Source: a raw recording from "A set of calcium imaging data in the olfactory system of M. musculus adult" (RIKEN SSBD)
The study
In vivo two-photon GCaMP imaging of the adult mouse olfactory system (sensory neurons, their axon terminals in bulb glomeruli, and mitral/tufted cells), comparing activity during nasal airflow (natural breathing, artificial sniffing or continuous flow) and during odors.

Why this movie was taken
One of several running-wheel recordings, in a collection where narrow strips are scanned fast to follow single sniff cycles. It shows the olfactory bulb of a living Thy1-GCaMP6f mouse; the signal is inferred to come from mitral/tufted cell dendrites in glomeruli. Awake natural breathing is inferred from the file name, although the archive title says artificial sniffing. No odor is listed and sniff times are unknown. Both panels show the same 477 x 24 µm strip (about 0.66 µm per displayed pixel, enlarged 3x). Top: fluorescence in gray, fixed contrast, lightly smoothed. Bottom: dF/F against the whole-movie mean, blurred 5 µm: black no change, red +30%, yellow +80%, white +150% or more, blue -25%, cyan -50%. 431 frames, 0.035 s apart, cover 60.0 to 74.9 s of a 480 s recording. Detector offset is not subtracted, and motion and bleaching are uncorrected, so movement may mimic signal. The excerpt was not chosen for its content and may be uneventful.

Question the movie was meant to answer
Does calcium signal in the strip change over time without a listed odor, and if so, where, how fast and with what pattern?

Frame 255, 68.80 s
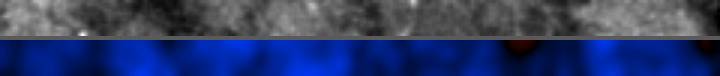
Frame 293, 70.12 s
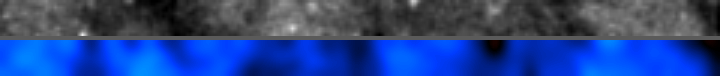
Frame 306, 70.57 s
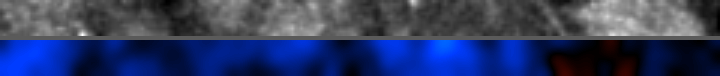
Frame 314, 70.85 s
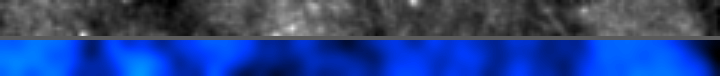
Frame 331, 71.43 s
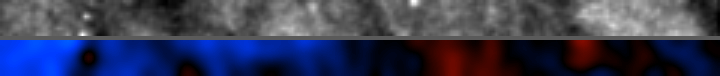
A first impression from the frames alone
Adjacent glomeruli alternate: the middle territory often rises as or after its neighbour runs down, but sometimes leads. Seen: the middle territory is the main region below its mean at 67.66 s and the strongest at 68.07 s. It is also low at 65.06, 65.89 and 71.92 s while the neighbour is raised, then rises by about 65.2, 66.03 and 72.06 s. At 60.83 s it is high while the neighbour is near its mean. The lag is not fixed, because it leads the rise at 71.47-71.50 s. Known: glomeruli differ in their sniff-phase preference and are linked by juxtaglomerular inhibition. Inference: its receptor input may have a late or exhalation-like phase, or inhibition from neighbours may delay it, with the order changing with breathing state. Opposite changes across a narrow gap are hard to produce by common movement.

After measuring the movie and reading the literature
Neighbouring glomeruli fire together but with different strengths
In an awake mouse with no odor listed, one patch of the smell center occasionally brightens when its neighbor does not, but over 15 seconds the two mostly rise and fall together, and the opposite moments are no more common than chance.

First, what could not be tested: no breathing trace comes with the movie, only 15 of 480 s are available, and no drug was applied. Sniff phase and inhibition therefore cannot be examined directly.

The finding says that two adjacent glomeruli in an awake mouse's olfactory bulb take turns. The instants are mostly real. At 67.66 s the middle territory (M1) is at -0.17 while its neighbour (D) is at +0.09; by 68.07 s M1 is +0.42 and D +0.06. At 71.92 s D is +0.22 and M1 -0.06, in reverse order by 72.06 s. At 65.89 s, however, D is at its mean, not raised. The difference is not noise (split-half r = 0.97) and is unrelated to in-plane motion.

The rule fails. D and M1 correlate at +0.72, positively in all four bands from 0.3 to 10 Hz, and opposite signs beyond 10% occupy 15 of 431 frames. Opposed slopes are rarer than in shifted data, but shifting also destroys the shared drive. A fairer null keeps that drive and scrambles only M1's private part. It predicts 8.3 and 5.2 opposed slopes in the two directions; 7 and 9 were seen, within range, the second near its upper edge (p = 0.07, or 0.33 with more territories kept). Continuous alternation of 3% sd would have been detected in 95% of simulations; rare isolated events might not.

There is no resolved mean delay: 19 ms, interval -7 to +46 ms. Twenty-four of 30 M1 upstrokes fall within one frame of one in D; at a stricter threshold 63% do. Pulse sizes are weakly related (r = 0.31, p = 0.034), and the lead near 71-72 s appears in about a quarter of surrogates. The simplest account is a shared fluctuation, presumably breathing, plus a private component of about half of M1's variance, differing in both size and timing of pulses. Its cause is untested. Colour scaling around the movie mean and a selection of stills could make rare chance opposition look like a rule. Scattered light may inflate the agreement; correlation fell to +0.35 after strong gap subtraction.

In three other movies, 0 of 12 adjacent pairs show excess opposition; one territory in movie 8 is independent of its neighbours but not significantly opposed.

The source paper could not be read. Sniff-locked activity without odor (PMC7378796) and glomerulus-specific timing with little evidence for lateral suppression (PMC8059884) are published. Nothing new is left beyond a null count for one pair.

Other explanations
1. Fixed late or exhalation-like phase of M1 (7%). For: M1 follows D near 65.1 and 68 s; peak lag is 34 ms in three of four bands. Against: mean lag 19 ms includes zero; 3-6 Hz zero-lag r +0.42; M1 leads at about 60.7 and 71.5 s. The decisive test, sniff alignment, cannot be run.
2. Lateral inhibition between D and M1 (5%). For: a few brief opposed moments; D up/M1 down p = 0.07 in one null. Against: partial correlation not negative beyond null, no excess of opposed moments over shared drive plus independent residual. Weak inhibition hidden under shared drive, or strip-wide inhibition, is not excluded. GABA block cannot be run.
3. Order changing with breathing state (6%). For: window lags from +69 to -173 ms. Against: surrogates give a comparable lead in 22-26% of runs, and the lag spread is not unusual (p = 0.16 and 0.33).
4. Motion or focus artefact (2%). For: uncorrected awake recording; axial motion cannot be measured. Against: small in-plane shifts unrelated to the residual, and a change that stops at the territory border.
5. Display and excerpting as contributors, compatible with the best explanation: dF/F against the whole-movie mean paints small differences around zero red and blue, and the first reader saw selected stills, which favours striking moments. These can make rare chance opposition look like a rule; they do not create the private signal.

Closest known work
Nearest, opened: PMC7378796. Baseline sniff-locking without odor in awake mice, imaged with GCaMP6f in sensory-axon glomeruli (90.3% locked with warped alignment), and in mitral/tufted cells. Same: awake, odor-free, about sniff-rate. Differs: breathing recorded and sniff-averaged; no pairwise analysis of neighbours in the passages read. Left as new: only a count of opposed moments for one pair, which is null.
PMC8059884 (opened): glomerulus-specific glutamate and calcium timing, spontaneous transients, and 'little evidence for MT cell suppression by lateral or feedforward inhibition'. Differs: mainly odor responses.
PMC6597857 (opened): mitral/tufted inhalation-linked responses differ in latency and duration. Differs: artificial inhalation with odor.
PMC13116878 (opened): odor-free awake basal activity is glomerulus-specific and affected by airflow. Differs: slower imaging, mean levels.
PMC3610170 (opened; abstract): awake mitral/tufted activity looks irregular but is predicted by sniff timing or global fluctuations. Differs: odor-evoked.
PMC6367436 (abstract only): strong lateral inhibition is scarce.

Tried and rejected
- Motion correction: no change.
- Strip-wide mean removal, as proposed: avoided, since it forces negative correlations; partial correlation used instead, null.
- Circular-shift null: kept, but not decisive because it removes the shared drive.
- Shared-drive surrogates for opposed moments and window lags: observation within range.
- Fixed lag: not resolved.
- Movie 8 territory d as true alternation: not significant.
- Injected alternation as sensitivity control.
- Not possible: sniff alignment, the other 465 s, GABA block, axial motion.

